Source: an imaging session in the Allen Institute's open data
# A motionless, REM-like episode and running recruit different mixes of inhibitory neurons

Half an hour into this recording, the mouse stopped moving for three and a half minutes. During the last 100 seconds of that stillness, the inhibitory neurons of its primary visual cortex became almost as active as they were during running, in a pattern seen at no other time. Then the mouse twitched, and within seconds the pattern dissolved.

The episode looks like rapid eye movement (REM) sleep, although no brain waves, muscle tone or pupil measurements were available to confirm it. Whatever its name, it exposed differences that running hides. Of the neurons most closely tied to movement, about a quarter became intensely active and another quarter stayed near their resting level. The tissue also appears to have shifted under the microscope, which exaggerates this division. What remains could be partly predicted from the cells' fast fluctuations during the rest of the hour, so it may be a standing feature of the circuit.

## The circuit and the experiment

Cortical inhibitory neurons come in several families. Parvalbumin (PV) cells inhibit the cell bodies of excitatory neurons, and somatostatin (SST) cells inhibit their dendrites. VIP cells mainly inhibit other inhibitory cells, especially SST cells, which inhibit them in return. Neurogliaform cells, common near the surface, spread a slow and diffuse inhibition. These families respond differently to visual input and to the chemical signals of arousal.

In this five-month-old female mouse, inhibitory neurons in general carried the calcium indicator jGCaMP8s. The families therefore appear together and cannot be told apart by their label. A two-photon microscope followed 499 cells for 63 minutes, in eight planes from 40 to 315 µm deep, roughly from layer 1 to the bottom of layer 2/3. Activity is given as the percentage by which fluorescence exceeds baseline (ΔF/F), and differences as points on that scale.

The mouse was head-fixed on a wheel and had no task. It saw 1,092 drifting gratings in eight directions, each lasting two seconds and followed by one second of grey. One kind of block varied contrast from 5% to 80%, and the other varied drift rate from 1 to 15 Hz. The pair of blocks ran twice, with six minutes of grey screen in between. The logged grating times were 20 seconds early and were realigned, and the order of contrasts and drift rates is inferred from the stimulus numbering. The mouse ran for only 5% of the session, at about 4 cm/s.

## Three ways to recruit inhibition

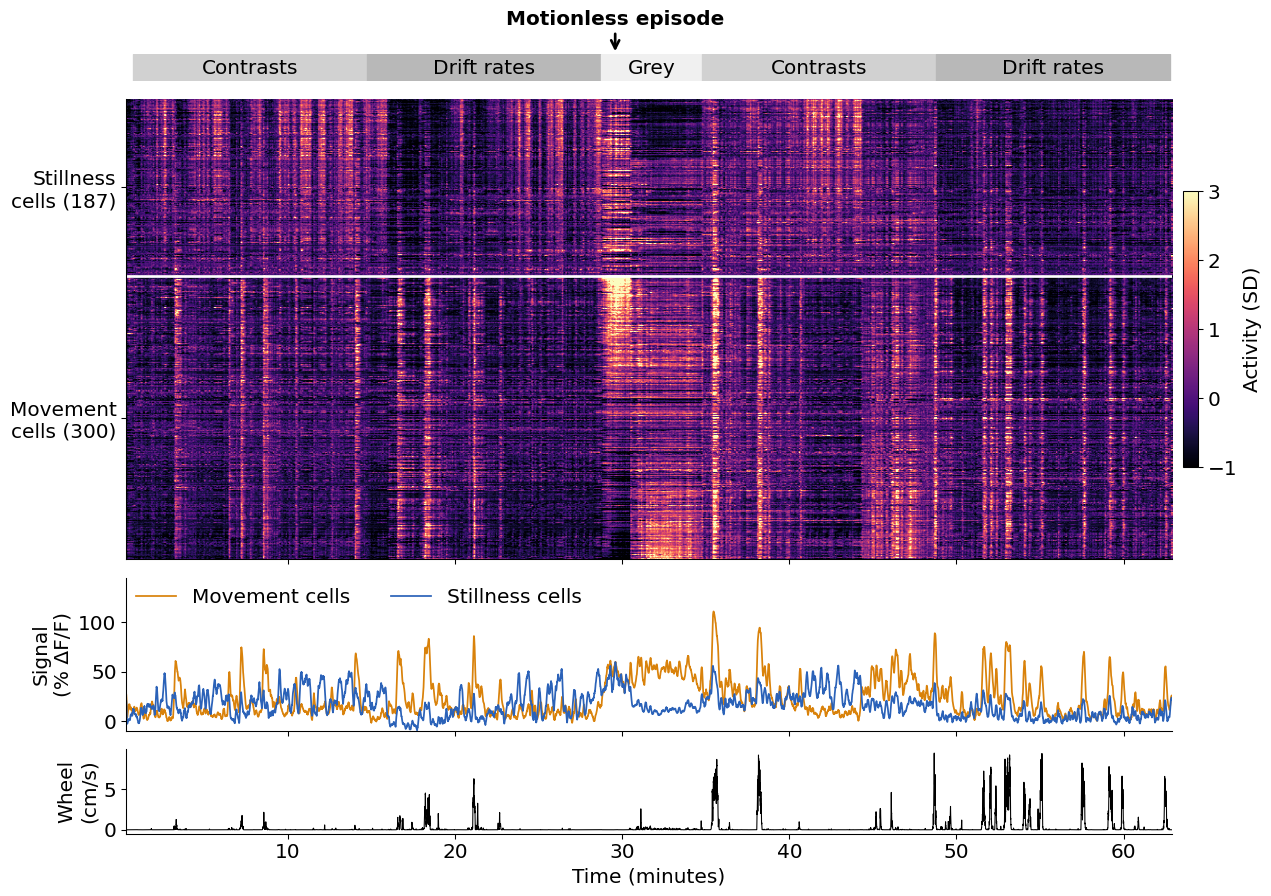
**1. Running and prolonged stillness favour different cells.** In the figure, each row is a neuron, and the bright vertical stripes in the lower group coincide with movements of the wheel. Running raised activity in 411 cells (82%) and lowered it in only 14, compared with the same gratings seen at rest. The excited cells gained a median of 30 points, but individuals varied widely: the middle 80% gained between 9 and 82.

Rest had its own active population. In 187 cells (37%), called stillness cells here, activity grew with the time since the last movement. They averaged 8% in the first five seconds after a movement and 21% after 15 to 40 seconds. A cell's tendency to do this was stable between the two halves of the session (correlation 0.87), and it survived removal of the background glow from surrounding fibres. Stillness cells made up 55% of the shallowest plane and 35% of the rest. They were not simply the inverse of the others, since 111 of them also rose during running. The remaining 300 cells excited by running are called movement cells.

Stillness cells took over in bouts. There were about 21 of these, with a median length of 18 seconds, filling 11% of the grating time (6% to 17%, depending on the threshold). None occurred in the last block, when the mouse ran most. I call these periods drowsy, on the evidence of the wheel and the cells alone.

Other work offers a mechanism. Inhibitory subtypes that are active in resting, oscillating cortex express more inhibitory acetylcholine receptors, whereas subtypes active during arousal show the opposite profile (Bugeon et al., 2022). A fall in acetylcholine could thus release one group while withdrawing drive from the other.

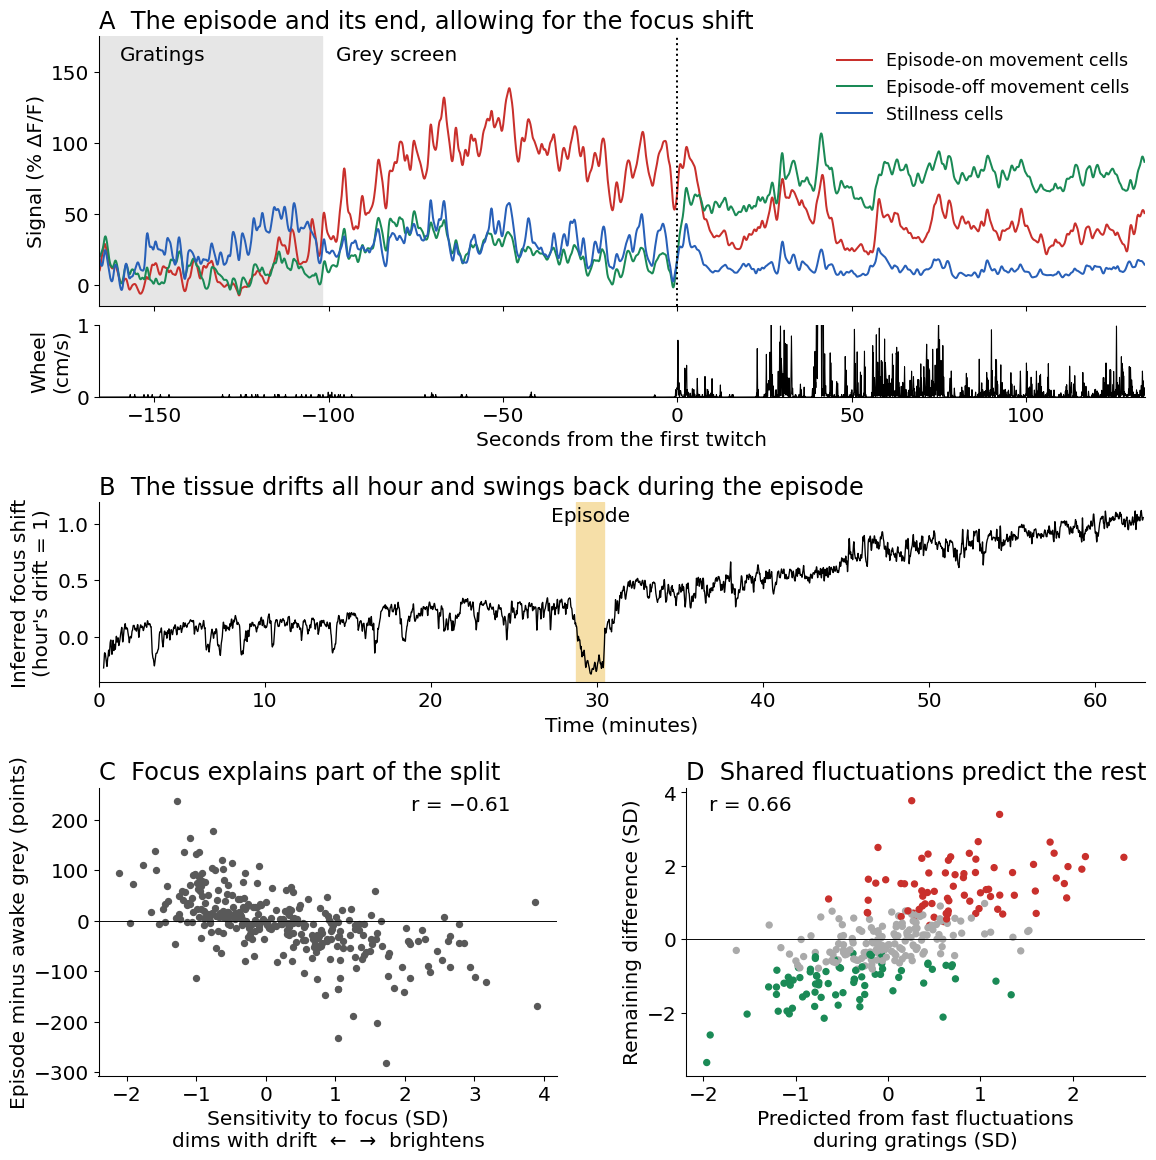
**2. One motionless episode recruited both groups at once.** The wheel registered no movement for 214 seconds, the longest such stretch of the session. Stillness cells rose first, as in a drowsy bout. Then, starting about 15 seconds before the gratings gave way to grey, some movement cells began to climb. They reached a plateau roughly 40 seconds later (panel A).

On that plateau the whole population averaged 45%. For comparison, it averaged 51% during running and 15% when the mouse sat still watching gratings. Activity came in large shared surges, twelve in 79 seconds. The mean correlation between pairs of cells was 0.23, against about 0.17 in ordinary rest and 0.10 later on the same grey screen.

That later period is the best control, because the screen stayed the same while the mouse fidgeted and was plainly awake. The population was quite active then too (35%), probably from restlessness as well as the absence of gratings. But different cells carried the activity. Stillness cells stood at 42% during the episode and at 12% afterwards. Measured against each cell's usual level, the episode's pattern was unrelated to the awake grey pattern (correlation 0.05). No ten-second stretch away from the episode and its edges matched it better than 0.40.

Head-fixed mice often fall asleep during imaging, can do so with their eyes open, and usually wake at the end of a REM period (Turner et al., 2020). Visual cortex is among the most active cortical regions in REM sleep (Wang et al., 2022). A progression from drowsiness, through intense activity without movement, to an abrupt awakening fits that picture. It is still an interpretation of a single event.

**3. The tissue itself appears to have moved during the episode.** When the brain shifts in depth, cells on one side of the focal plane brighten and cells on the other side dim, whatever their firing. The jolts of running produced such a see-saw, and largely the same cells brightened or dimmed slowly over the hour (correlation 0.62). Read as a gauge of focus, this pattern drifted in one direction all session (panel B). In the episode it swung back by about half the hour's drift, building over a minute. Most of that swing reversed within three seconds of the first twitch.

A movement cell's sensitivity to focus predicted how its signal differed between the episode and the awake grey screen (panel C; correlation −0.61). Focus accounts for a quarter to a half of the variance in that difference. Allowing for it lowers the stillness cells' plateau to 31% and the population's to 41%, so the overall activation stands.

Swelling blood vessels are a plausible cause. In REM sleep, cortical arterioles widen to about 40% above their waking diameter over a minute or so, and constrict within seconds of waking (Turner et al., 2020). The timing here is similar, although neither vessels nor depth were measured directly.

**4. Cells that look alike during running still parted in the episode.** With the focus shift allowed for, 24% of movement cells were at least 20 points more active in the episode than on the awake grey screen, and another 24% were at least 20 points less active. These episode-on and episode-off cells are the two ends of a continuum. During running they averaged a similar 79% and 67%. During the episode they averaged 95% and 25%, and on the awake grey screen 39% and 71%. The off cells rose modestly at first, then sank to about their resting level. They climbed from 15% to 63% within about three seconds of the first twitch, whereas on cells took about ten seconds to subside.

The size of a cell's running response said little about which way it would go (rank correlation 0.22). Depth gave a similarly weak hint. On cells outnumbered off cells by nearly two to one in the upper four planes, and were outnumbered three to two in the lower four.

The best predictor was which other cells a neuron fluctuated with. Fluctuations lasting less than about three seconds, taken from still periods in the grating blocks, predicted each cell's difference with a correlation of 0.66 (panel D). The rule was learned from cells in other planes, and shuffled cell identities never exceeded 0.18. These fluctuations also carry tissue motion, and without the allowance for focus the correlation is inflated to 0.80. The shape of a cell's grating responses predicted the split too (0.46), which suggests a real difference between cells, although some optical contribution may remain.

My guess is that the episode separated two chemical signals that normally arrive together. Running raises both acetylcholine and noradrenaline. In REM sleep, cholinergic neurons are active while the noradrenaline-releasing neurons fall silent (reviewed by Osorio-Forero et al., 2022). Episode-on cells may follow acetylcholine, which is known to excite VIP and layer 1 cells through nicotinic receptors (Alitto and Dan, 2013). Episode-off cells may need noradrenaline or another waking signal, or they may be inhibited by the on cells. PV cells, which are more active in REM than in slow-wave sleep (Niethard et al., 2016), could also contribute to the episode.

## What gratings do to the population

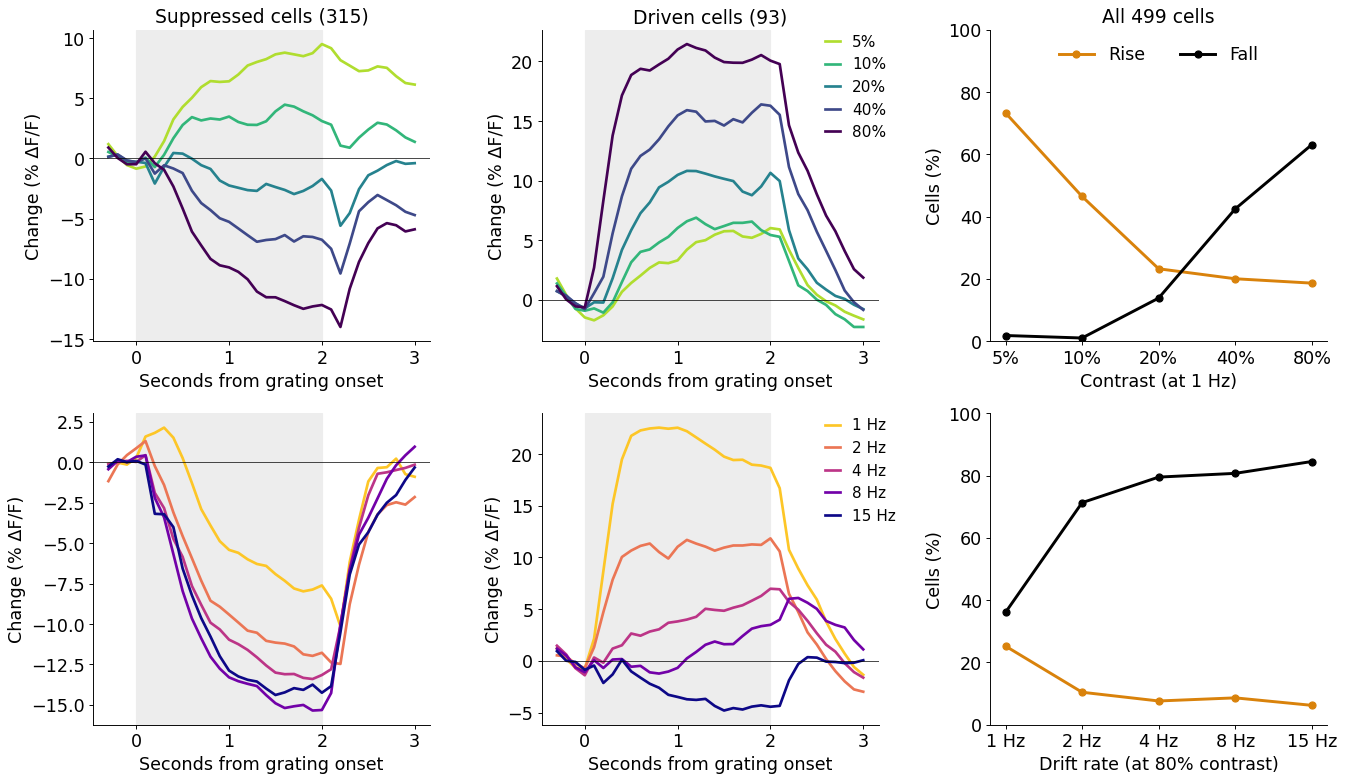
**5. Strong, fast gratings turn most inhibitory cells down.** With the mouse still, 73% of cells rose during a 5% contrast grating, relative to the moment before it appeared. At 80% contrast, 315 cells (63%) were suppressed and only 93 (19%) were driven. The population's mean response changed sign between 20% and 40% contrast. Faster drift deepened the suppression, until at 15 Hz 85% of cells fell and 6% rose. The raw cell-body signals showed the same trend.

The driven minority behaved in the opposite way, growing steadily with contrast. These cells made up 34% of the two deepest planes but only 12% of the upper four. They strongly preferred slow motion, gaining 21 points at 1 Hz and dipping slightly below baseline at 15 Hz. Running enlarged their response to strong, slower gratings from 14 to 25 points.

The percentages depend on the reference, because one second of grey is too short for full recovery. Against the few trials on which the screen stayed blank, 66% of cells were still suppressed at 15 Hz. The rise at 5% contrast is less secure. The population gained 6.7 points against 1.3 on blanks, but reached a similar level on both, and only 15 cells passed that stricter test individually. Likewise, the identical 80%, 1 Hz grating suppressed only 36% of cells in the drift-rate blocks, where the starting level was already lower. Activity during that grating was 15% in both kinds of block.

VIP cells are known to prefer faint gratings and SST cells strong ones, probably through mutual inhibition (Millman et al., 2020). The driven cells here are plausibly rich in SST cells. Two features suggest that this rivalry is not the whole explanation. The suppressed group is too large to consist of VIP cells alone. And suppression was most widespread at high drift rates, where the driven cells had stopped responding. Inhibition may come from cells outside the imaged volume, or fast gratings may reduce the local excitation on which most inhibitory cells depend.

**6. The end of a slow grating causes a brief further drop.** A suppressed cell might be expected to rebound as soon as the stimulus disappears. After 1 Hz gratings, many instead dipped, reaching a trough about 0.2 seconds after the offset. At 40% contrast, 238 cells (48%) fell and one rose, with a population mean drop of 3.5 points. Those that fell included 144 cells of the suppressed group, so the dip is more than the fading of driven responses. The surrounding fibres dipped too, and subtracting their glow in full halves the number of dipping cells. The dip was most widespread at 20% contrast and all but absent at 5%.

Fast gratings ended differently. At the same moment after an 8 Hz grating, 295 cells were already recovering and only 11 fell. Contrast also left a longer trace. A full second after an 80% grating the population stood at 14%, compared with 24% after a 5% grating.

One possible reading is that a slow grating supplies both excitation and suppression, and that the excitation stops first. For a fraction of a second the suppression then acts alone. A fast grating supplies little excitation to lose, so its removal brings immediate relief. A brief burst of inhibition triggered by the offset could produce the same dip.

## Seeing while drowsy

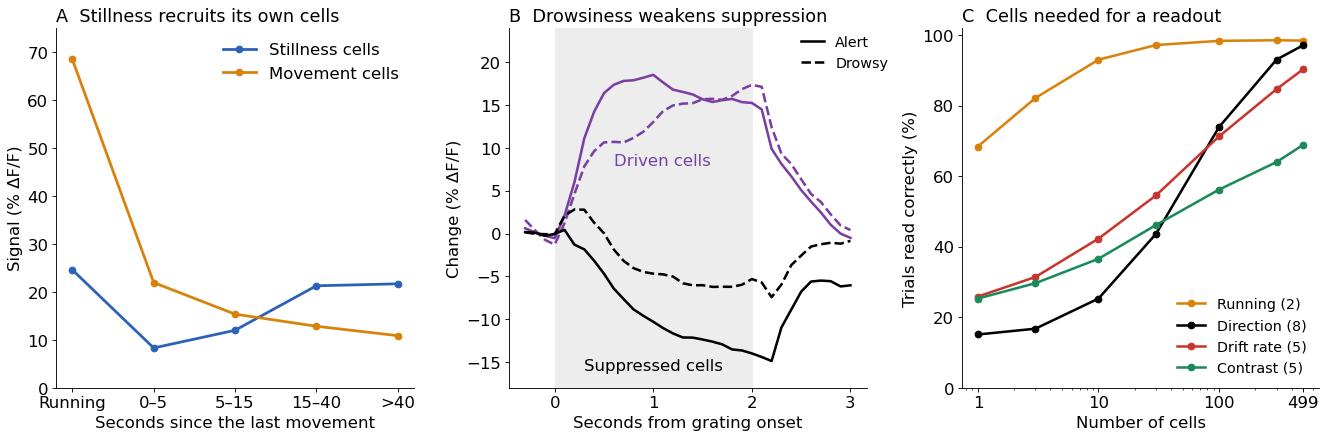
**7. Drowsiness slows visual responses but spares their information.** As the time since the last movement lengthens, stillness cells overtake movement cells (panel A). That balance, measured on the neighbouring trials, distinguishes the drowsiest third of still trials from the most alert third.

On drowsy trials the driven cells started more slowly (panel B). Between 0.4 and 1 second they gained 11 points, against 17 on alert trials, yet both responses reached 16 points by the end of the grating. The slowing was much weaker when drowsiness was judged from the wheel alone. The driven cells' response to faint gratings also shrank, from 7 points to 2, although that evidence is weaker. Suppression by strong gratings fell from 11 points to 5, and it weakened in each of the three blocks that contained drowsy bouts. Most of this change follows from how drowsiness is defined: the suppressed movement cells started from 11% instead of 25%, so they had less activity to lose.

Information about direction did not decline. The direction of a strong grating could be read from the population on 99% of drowsy trials and 91% of alert ones. The apparent drowsy advantage was not reliable, so the safe conclusion is that nothing was lost. All 15 strong, slower gratings in the minute before the grey screen were read correctly, although the mouse was by then motionless and the episode was beginning.

The eyes were therefore probably open, and visual signals were still reaching cortex. This counts against deep sensory disconnection just before the episode. Arousal probably sets the background drive and the speed with which inhibition is recruited, while the wiring that makes each cell selective keeps working.

**8. Almost any ten cells reveal running, but direction is concentrated in a minority.** On held-out trials, a single randomly chosen cell distinguished running from stillness with 68% accuracy, and ten cells reached 93%, where chance is 50% (panel C). Ten random cells identified one of eight directions of a strong, slower grating only 25% of the time, against a chance level of 12.5%. A hundred cells reached 74%, and all 499 reached 97%. The full population identified drift rate on 90% of trials and contrast on 69%, where chance is 20%.

Responses depended on direction in 54% of cells, but the information was unevenly spread. The ten best-tuned cells, chosen on separate trials, reached 59%. Ninety driven cells gave 89% accuracy, whereas ninety suppressed cells gave 58%. The background glow from surrounding fibres also carried direction (83%), but removing it from each cell left accuracy at 96%.

This difference is what one would expect from two kinds of input. Arousal is broadcast, so almost any cell reports it. Direction preference probably arises from biases in each inhibitory cell's excitatory inputs, which may be small in most cells and strong in a few.

## What this session suggests

In this mouse, inhibition in upper visual cortex did not follow a single scale from quiet to aroused. Running, drowsiness and the REM-like episode each recruited a different mixture of cells, while strong gratings lowered the activity of most cells and drove a minority that was commoner at depth. The grating results rest on hundreds of trials. The episode happened once, in tissue that seems to have moved, and both its identity as sleep and the cell families involved remain guesses. It does yield a testable prediction: with the focus held steady, episode-on and episode-off cells should differ in molecular type, and in their receptors for acetylcholine and noradrenaline, even though running excites them about equally.

